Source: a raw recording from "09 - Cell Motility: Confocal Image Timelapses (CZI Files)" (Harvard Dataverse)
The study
Live cells with a constitutive red reporter were imaged hourly in hydrogels (3D culture inferred) under three conditions: Control, Stiff and CondMed (inferred: untreated, gel stiffening, conditioned medium). Each has three gels and three fields per gel, filmed in four sessions. Species, cell type, gel composition, and treatment timing and dose are not stated.

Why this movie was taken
It is one of many recordings collected to track cell motility; it was not chosen for what it shows and may be uneventful. This is CondMed, gel 3, field 1. Left (grey): red reporter, maximum projection of 27 confocal planes (nominal step 5.67 µm), so movement in depth is lost. Right: the same signal in red over brightfield (grey, middle plane only), used by the authors to track gel drift. Nine frames, 1 h apart, span 8 h, labelled hours 37-45 (file clocks suggest about 2 h later; hour 0 is undefined). Each panel is 639 µm wide, 1.07 µm/pixel. Drift is uncorrected: motion shared by the whole field is gel or stage drift. Cells may brighten or fade by moving into or out of the imaged depth, and lack of red does not mean lack of reporter. The brightest parts saturate; contrast is set per movie.

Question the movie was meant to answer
Do cells in this gel move or change shape over these hours, beyond any shared drift, and if so how?

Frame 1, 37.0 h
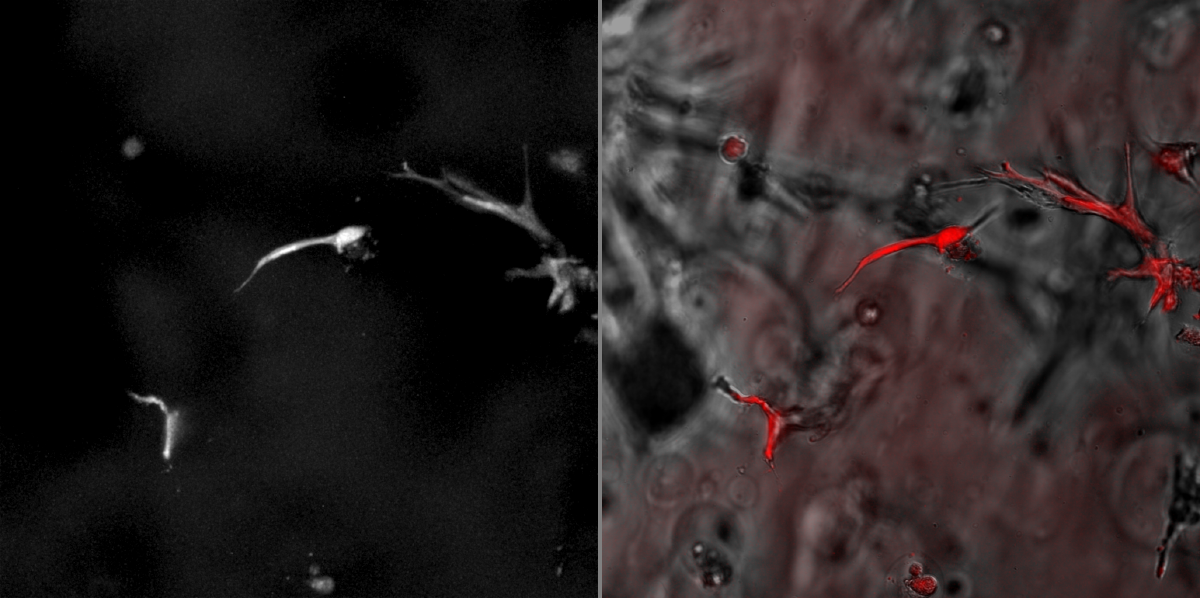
These are living cells carrying a constitutive reporter, apparently embedded in a 3D hydrogel and exposed to conditioned medium, whose secreted factors might alter spreading or migration. In other 3D gels, elongated cells push out actin-rich protrusions, grip the matrix through adhesions and contract to pull the body along, making room by squeezing or by cutting the matrix with proteases. Hourly imaging asks whether these cells do so here, beyond any gel drift they all share.

At 37 h the cells are in mixed states. A central cell is strongly polarised, with a compact, bright body and a single tapering process about 130 µm long; the granular clump against its body could be blebs, debris or a neighbour. Near the edge, a larger branched structure, perhaps more than one cell, sends long, thin arms into the gel and has a cluster of short, blunt lobes. A smaller bent cell continues in brightfield beyond its reporter signal, so its tip is either too dim to detect or belongs to another cell. Several rounded cells, around 20 µm across, have no visible processes and may be unspread, dividing or dying. The long arms show that some cells have already spread, but one frame cannot tell whether they are advancing, retracting or holding still.

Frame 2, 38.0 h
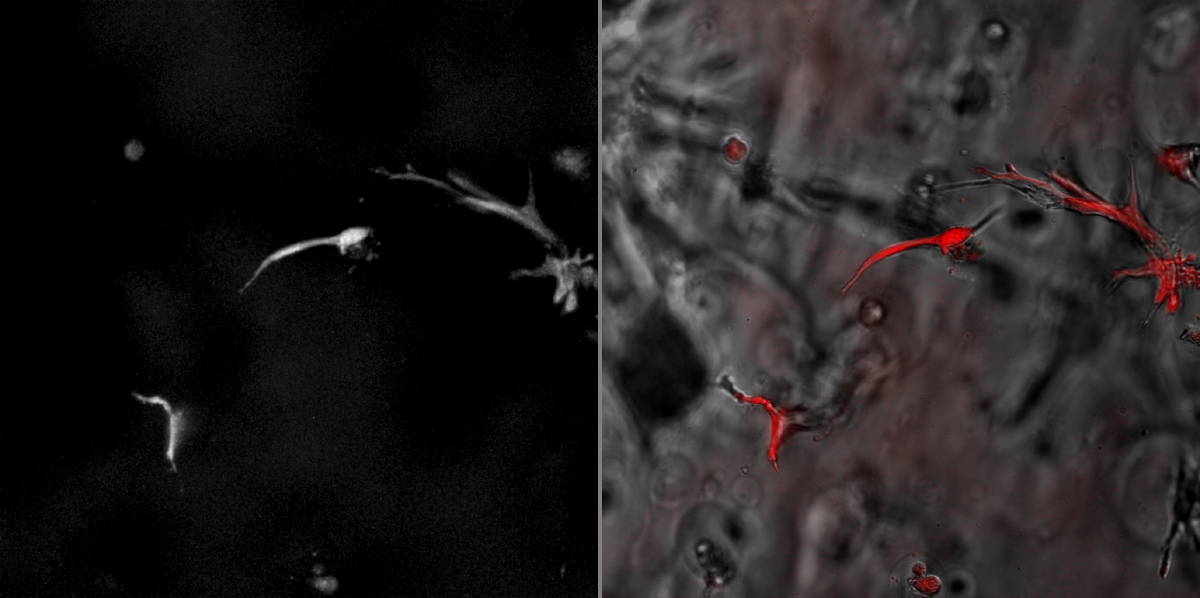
The branched cell near the edge is remodelling its arms while the cell bodies hold still. Reporter in its long leading arm reaches roughly 20 µm further into the gel, opposite to the small shared shift of about 4 µm seen in the round, central and bent cells, so drift does not explain it. Brightfield already showed fine threads ahead of the reporter at 37 h, so part of the gain is probably cytoplasm filling existing processes. Over the same hour, the reporter in its upright side arm withdraws by about 25 µm toward the body, leaving a faint thin strand in brightfield. That looks like a retracting process trailing a retraction fibre, though tilting could contribute and all reporter signal fades somewhat this hour. Growth of one arm as another shrinks would fit actin-driven protrusion competing with contractile retraction, but the reporter shows neither actin nor force.

The cell's lobed region stays in place, so this is shape change rather than migration so far. The central cell keeps its length and polarity, and the rounded cells remain unspread. The bent cell keeps its kink while reporter in its lower tip advances about 10 µm along thin threads that brightfield also showed an hour ago.

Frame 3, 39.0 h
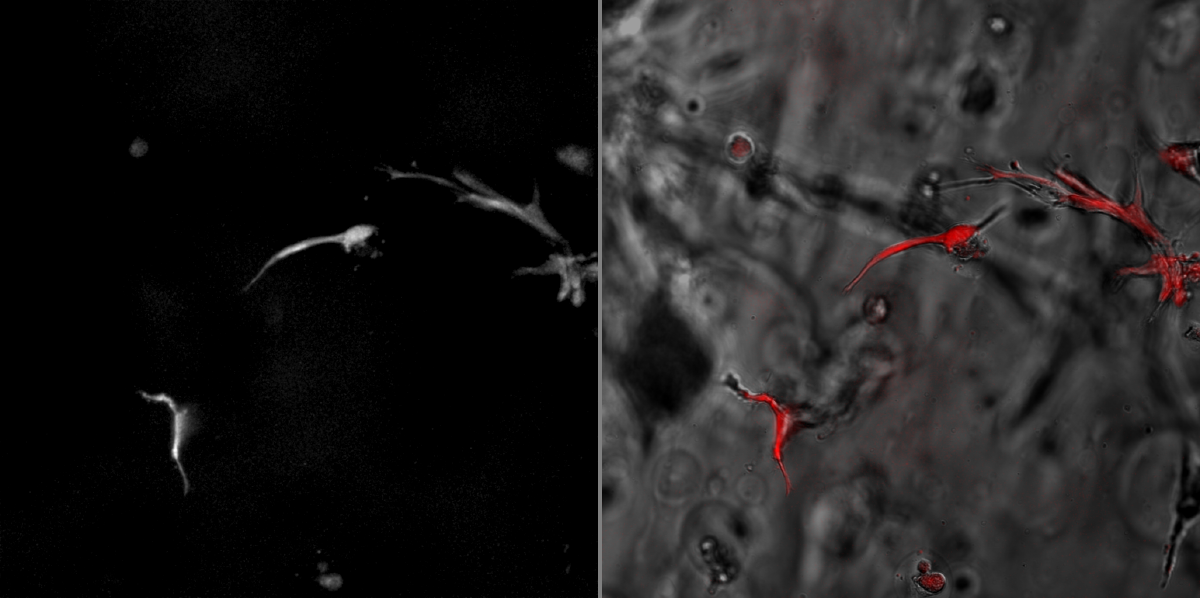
The bent cell pushes cytoplasm into its lower arm. The reporter-filled tip moves roughly 25-30 µm further along the arm while the opposite arm and the kink shift only with the shared drift of about 6 µm. An hour ago brightfield showed a hair-thin thread along this same path, with a speck of reporter near its end, so most of the gain is an existing fine process thickening and filling; its outermost reach grows by perhaps 7 µm and ends in a small fork. This would fit actin and cytoplasm consolidating a probing filament into a sturdier protrusion, though the reporter shows no actin. Because the rest of the cell stays put, it is building one end rather than migrating; contraction of the other arm would be needed to carry the body forward.

The branched cell's long arm pauses, its reporter-filled tip moving only with the drift while fine threads in brightfield run about 15 µm ahead of it. Reporter in its side arm withdraws another 15 µm or so, and the brightfield strand thins with it. This second step supports gradual retraction or emptying of that arm, although tilting remains possible. The central cell keeps its process, and the rounded cells remain unspread.

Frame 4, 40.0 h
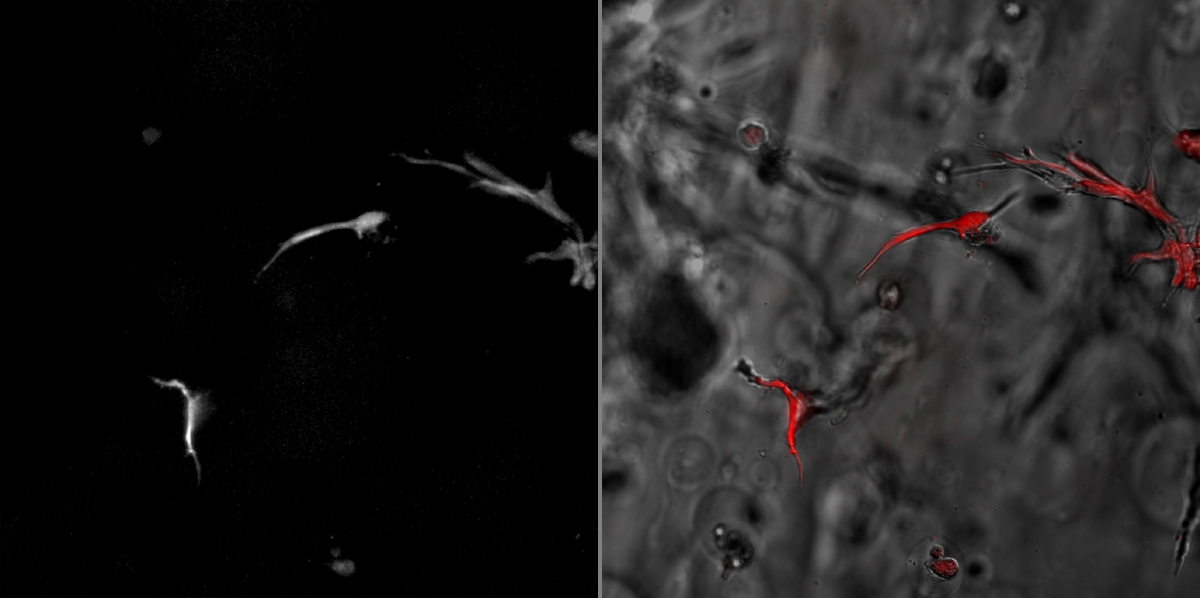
The cells mostly hold their shapes this hour, and nearly all the displacement belongs to the gel or stage. Rounded cells, the central cell, the bent cell and unlabelled brightfield structures all shift together by about 20 µm, more than three times the previous hour's drift. The rounded cells have no visible processes to pull with, so this common motion is not evidence of crawling.

Within that moving frame, the bent cell keeps its kink and its newly filled lower arm, which neither grows nor retracts clearly. Adhesion to the matrix or simple confinement by the gel could hold it there. The branched cell's side arm shortens by about 6 µm at most, so its withdrawal is slowing, as expected if the tension pulling it in is relaxing or the remaining stump is better anchored. Its long arm trails the drift by at most about 5 µm, too little to call retraction. The central cell keeps its single process. The spread cells are therefore quieter than in the previous two hours, so far without whole-cell migration.

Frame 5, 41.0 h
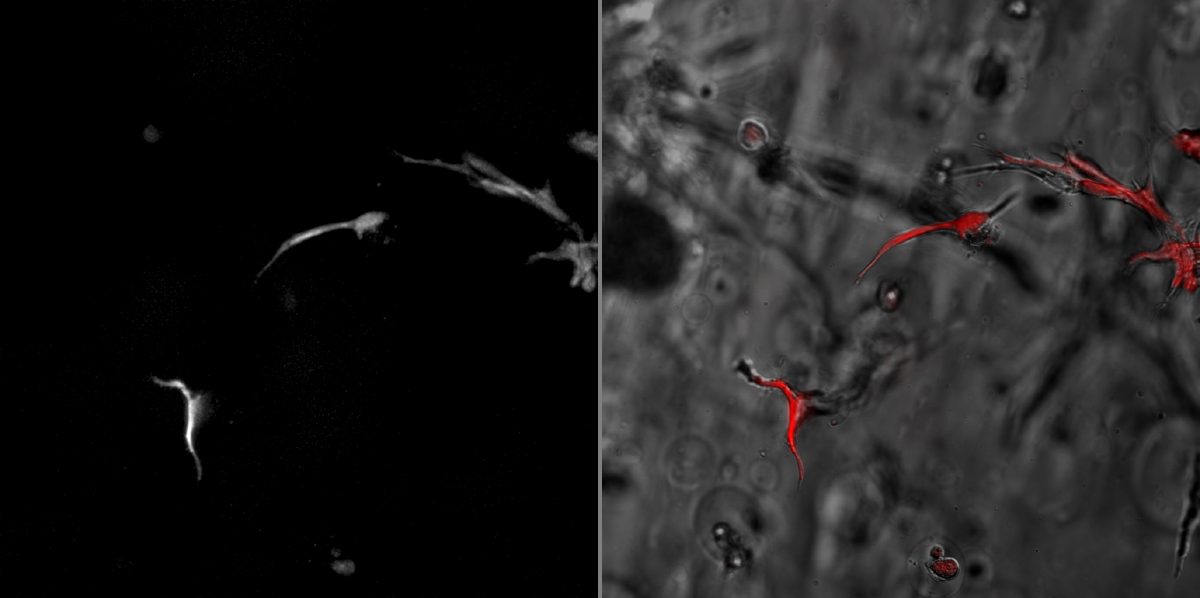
The embedded cells hold position this hour. The rounded, central and bent cells are nearly stationary, so the previous hour's displacement of about 20 µm has stopped, supporting gel or stage movement rather than cell movement as its cause. The largest change is not cellular migration as far as can be judged: a dark, out-of-focus, unlabelled body shifts roughly 100 µm while its embedded neighbours stay put, so it is probably loose material or a bubble outside their layer.

The branched cell goes on trimming itself. Its side arm shortens by a further 7-9 µm with no drift to explain it, so its retraction is still under way, and a round knob that stood beside its long arm collapses, leaving only a small bump of reporter on the shaft; the cell may have reabsorbed a bleb or short branch there. The long arm itself holds. The bent cell keeps its length, and its lower arm looks smoother where a small knob stood. This may mean cytoplasm is evening out along the extension, although a slight change of tilt could look the same. The central cell keeps its polarity without advancing, so an elongated shape here does not by itself mean active migration.

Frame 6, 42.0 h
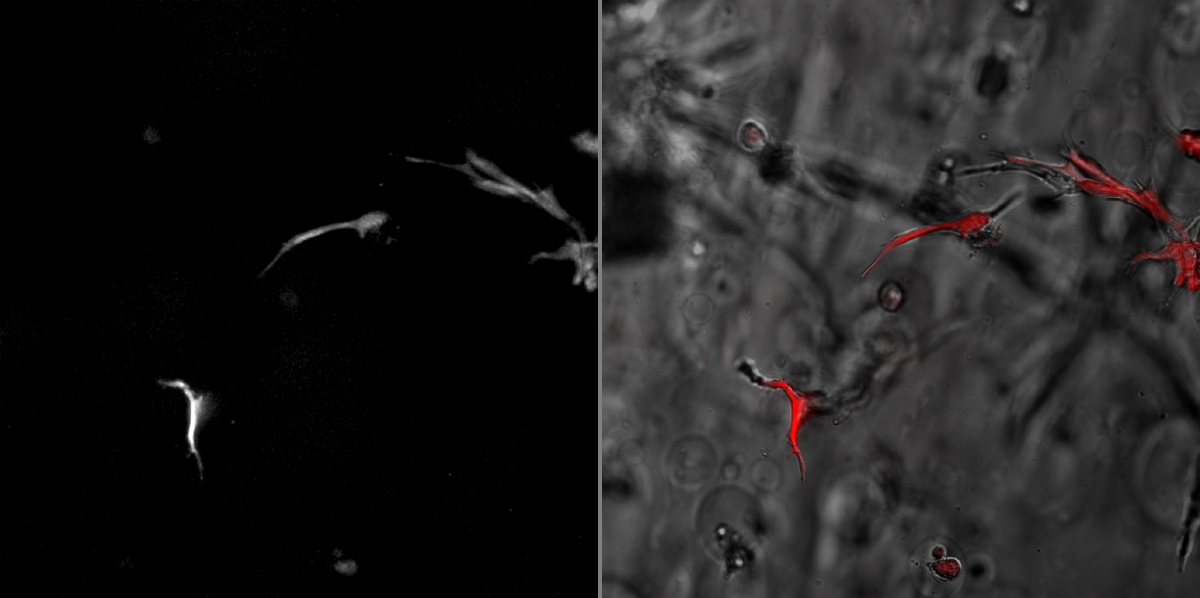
The cells remodel their processes slightly but do not migrate: the rounded cells and the bodies of the central and bent cells stay within about 4 µm of their earlier positions.

The branched cell's long arm narrows, and its reporter-filled tip draws back about 8 µm toward the body. Reporter signal is dim across the whole field, which could hide a thin tip, but the fine brightfield threads ahead of it also fall back by some 15 µm, so this looks like real retraction. The thicker strand beside it belongs to an unlabelled-looking neighbour: it runs from a granular spindle-shaped body pressed against the arm's base, so it is not an emptied part of the arm. The upright side arm loses perhaps 5 µm more and is now a short, pointed stump.

The bent cell's lower arm keeps its length but narrows again beyond a small side spur, so its filling is not steady; cytoplasm may move back and forth, or the arm's tilt may vary. The central cell's tip withdraws a few micrometres at most, too little to call retraction. These small tip changes without body displacement suggest cells probing or holding the gel rather than travelling through it.

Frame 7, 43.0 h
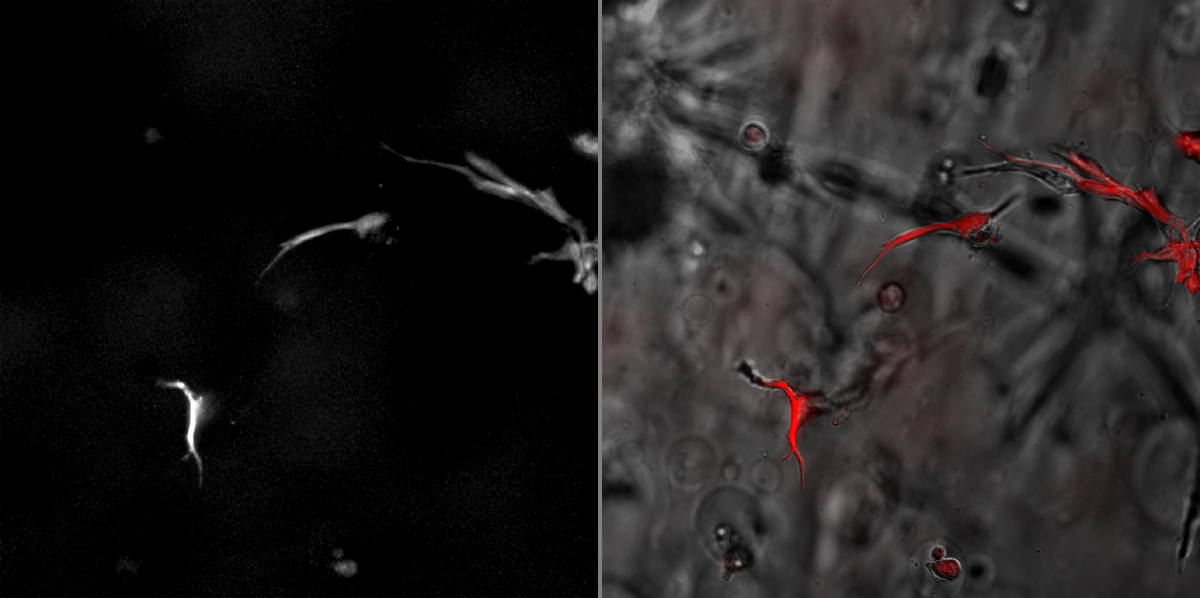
The spread cells probe the gel at several tips while their bodies stay put. The branched cell's long arm makes the biggest change: its reporter tip reaches about 25-30 µm further as a fine tapering thread, reversing last hour's withdrawal, while its lobed region and the rounded cells barely move. Fine threads in brightfield advance with it, by some 15 µm, back to about where they reached at 39-41 h, so the arm seems to be re-exploring ground it recently gave up. The bent cell's spur lengthens to a side branch of roughly 10-15 µm, visible in brightfield as well, and its lower tip gains about 8 µm. The central cell shows a short side prong near its tip. New branches beside a tip fit actin-driven protrusions, probably testing for adhesion; in other cells such protrusion-retraction cycles serve to probe the surroundings (PMC8942371).

Part of the apparent gain is better detection: reporter haze and most cells brighten together across the field, and a faint cell in an unlabelled-looking cluster becomes visible. The central cell's main tip also seems to gain about 9 µm, but brightfield shows little change in its reach, so that gain is probably brightness rather than growth. There is still no whole-cell migration.

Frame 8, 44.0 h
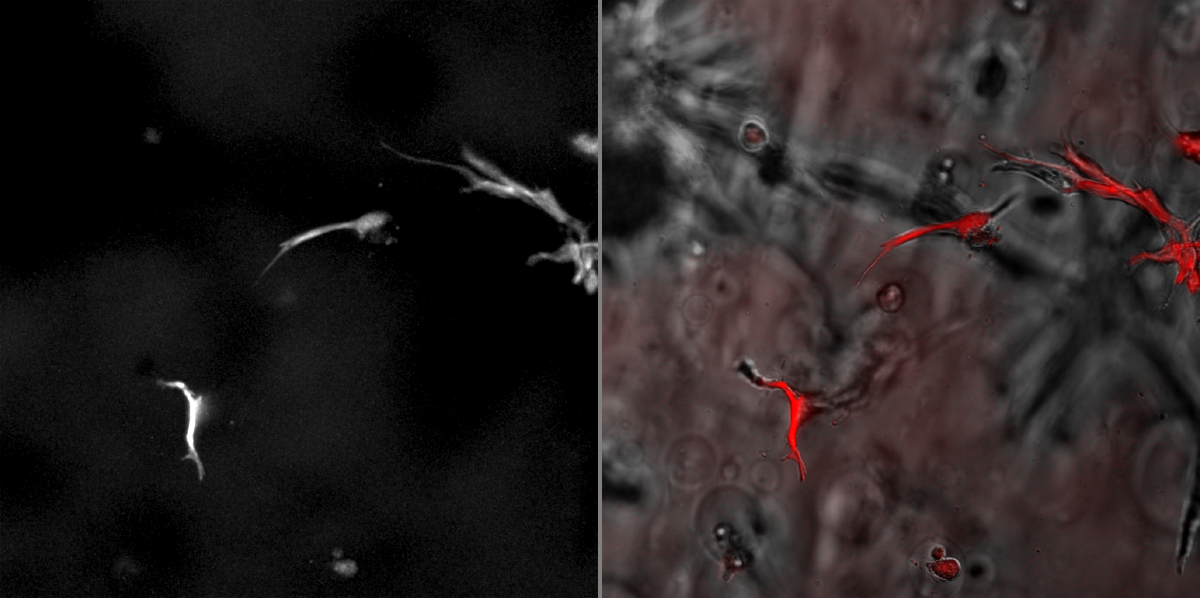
An unlabelled-looking neighbour of the branched cell suddenly pulls in its process. The straight strand that had run from its granular body alongside the long arm loses about 30 µm of its outer end within the hour and now stops in a short hooked tip, while the debris it pointed to stays in place. Loss of adhesion at the tip followed by contraction would fit such a large withdrawal, but brightfield samples one plane, so the process could also have swung out of it.

The branched cell remodels without moving its body. A spur roughly 15 µm long appears at the base of its long thin arm, where a similar one stood at 39-40 h, and its broad arm parallel to the long one reaches 6-8 µm further. The upright side arm is now only a blunt corner, the long arm holds its reach and the lobes stay in place. The arm projecting from the lobed region becomes blunter. New protrusion beside a stable one fits local actin assembly, though tilting could also contribute.

The bent cell draws its lower tip back about 6-8 µm, while its side branch persists and broadens at its base. This happens as reporter signal rises further, so sensitivity alone does not explain the tip's retreat. The central cell and rounded cells hold still.

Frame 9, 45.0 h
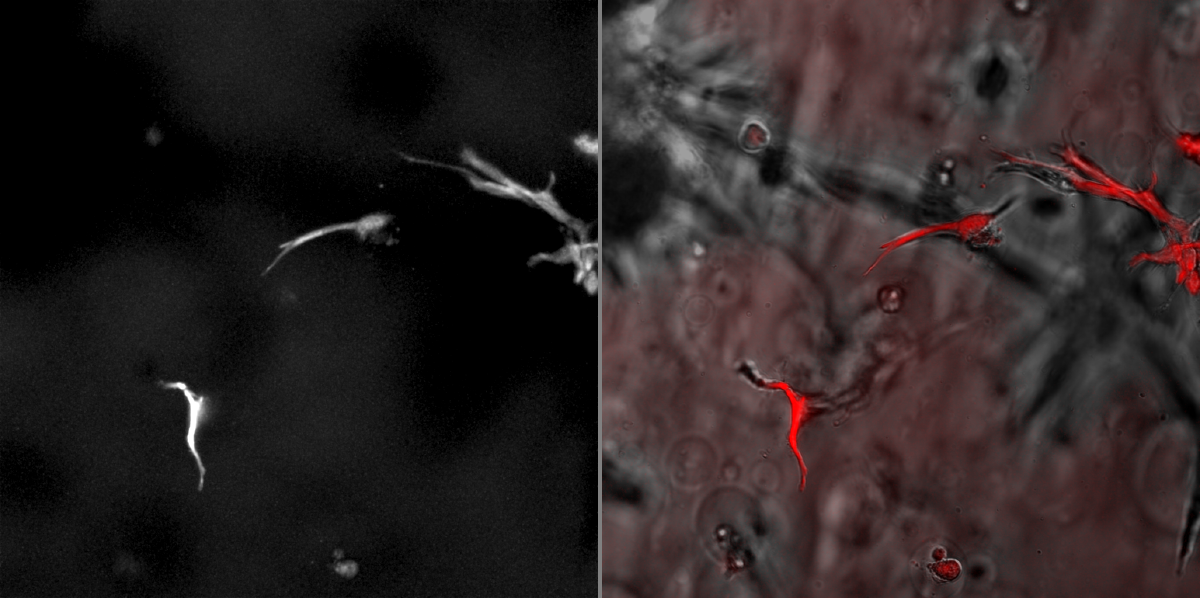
The spread cells keep swapping protrusions without moving their bodies. The branched cell draws its long thin arm back by roughly 15 µm, undoing much of the extension at 43 h, and the spur beside its base shortens into a blunter end. Meanwhile, a slender curved prong about 20 µm long rises from the corner where the upright side arm had shrunk away, and it points along the faint strand that arm left in the gel. The cell is therefore rebuilding about a third of the arm it had lost, probably by actin-driven outgrowth, perhaps along a retained retraction fibre or channel, though tilting could contribute.

The central cell's tip withdraws about 10 µm while its side prong persists more distinctly. The bent cell's lower arm lengthens by a similar amount and tapers to a single tip, and its side branch disappears. The unlabelled-looking neighbour does not restore its straight process; its end now curls and frays.

The lobes, cell bodies and rounded cells shift only 1-3 µm. Across these eight hours, then, the spread cells change shape in largely reversible bursts, but none clearly travels in the imaging plane, and this field alone cannot credit conditioned medium with the behaviour.

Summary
The cells, apparently embedded in a 3D gel, fall into two groups: spread cells that remodel thin processes, and rounded cells that stay unspread. Probably, actin-driven protrusion lengthens the processes, adhesion holds some and contraction withdraws others, but the reporter shows none of this machinery.

From 37 to 38 h reporter advanced about 20 µm in the branched cell's long arm while its side arm lost about 25 µm; the side arm kept shrinking, ever more slowly, to a blunt corner by 44 h, then regrew a prong of about 20 µm from the same spot. From 37 to 39 h the bent cell filled its lower arm, mostly along a fine thread that brightfield already showed, and kept it. The whole field shifted about 20 µm from 39 to 40 h, then nearly stopped. The branched cell's long arm withdrew at 42 h, extended about 25-30 µm at 43 h and retreated by 45 h. The central cell developed a forked tip from 43 h, and the bent cell carried a side branch at 43-44 h that was gone at 45 h. Between 43 and 44 h an unlabelled-looking neighbour lost about 30 µm of its straight process.

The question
Largely answered for this field: the spread cells change shape beyond shared drift, but none clearly migrates. Between 37 and 45 h, the bodies of the central, bent and rounded cells all move about 28 µm with the brightfield background, leaving only a few micrometres between them. The same comparison readily finds a traveller in a control gel of this session, where one small cell moves about 105 µm in four hours after drift correction. Staying in place while cycling protrusions is known from fibroblasts in collagen, which rarely translocate over similar times (PMC2764386); whether these cells are fibroblasts is unknown. The 37 and 39 h frames best show the bent cell's arm filling and the side arm shrinking; 41, 43 and 45 h show the long arm extending and retreating. Movement in depth and bursts between hourly frames remain possible, and the branched cell is partly outside the field. One field cannot reveal an effect of conditioned medium.

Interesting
First, the bent cell brightens steadily from 39 h although most other signal falls until about 42 h and then rises. That dip is shared by the haze, the central cell and fields in other gels, including controls, so it is a change in detection rather than biology, and it makes the central cell's dimming weak evidence of anything cellular. The bent cell's rise against it may reflect reporter level, cell thickness or depth. Full-depth stacks with a second volume marker would separate these.

Second, the side arm left a faint strand in brightfield, and the new prong rises along it. The cell may reuse a retraction fibre or a channel in the gel; confidence is low, from one event. A membrane dye with labelled matrix, imaged every few minutes, would show which.

Third, the unlabelled-looking neighbour's process lay beside the branched cell's long arm, and the long arm held its reach when that process withdrew, retreating only an hour later. So it did not need the outer process for support at once, though the later retreat could be a delayed effect or coincidence. Severing such a process by laser would test whether it guides the arm.

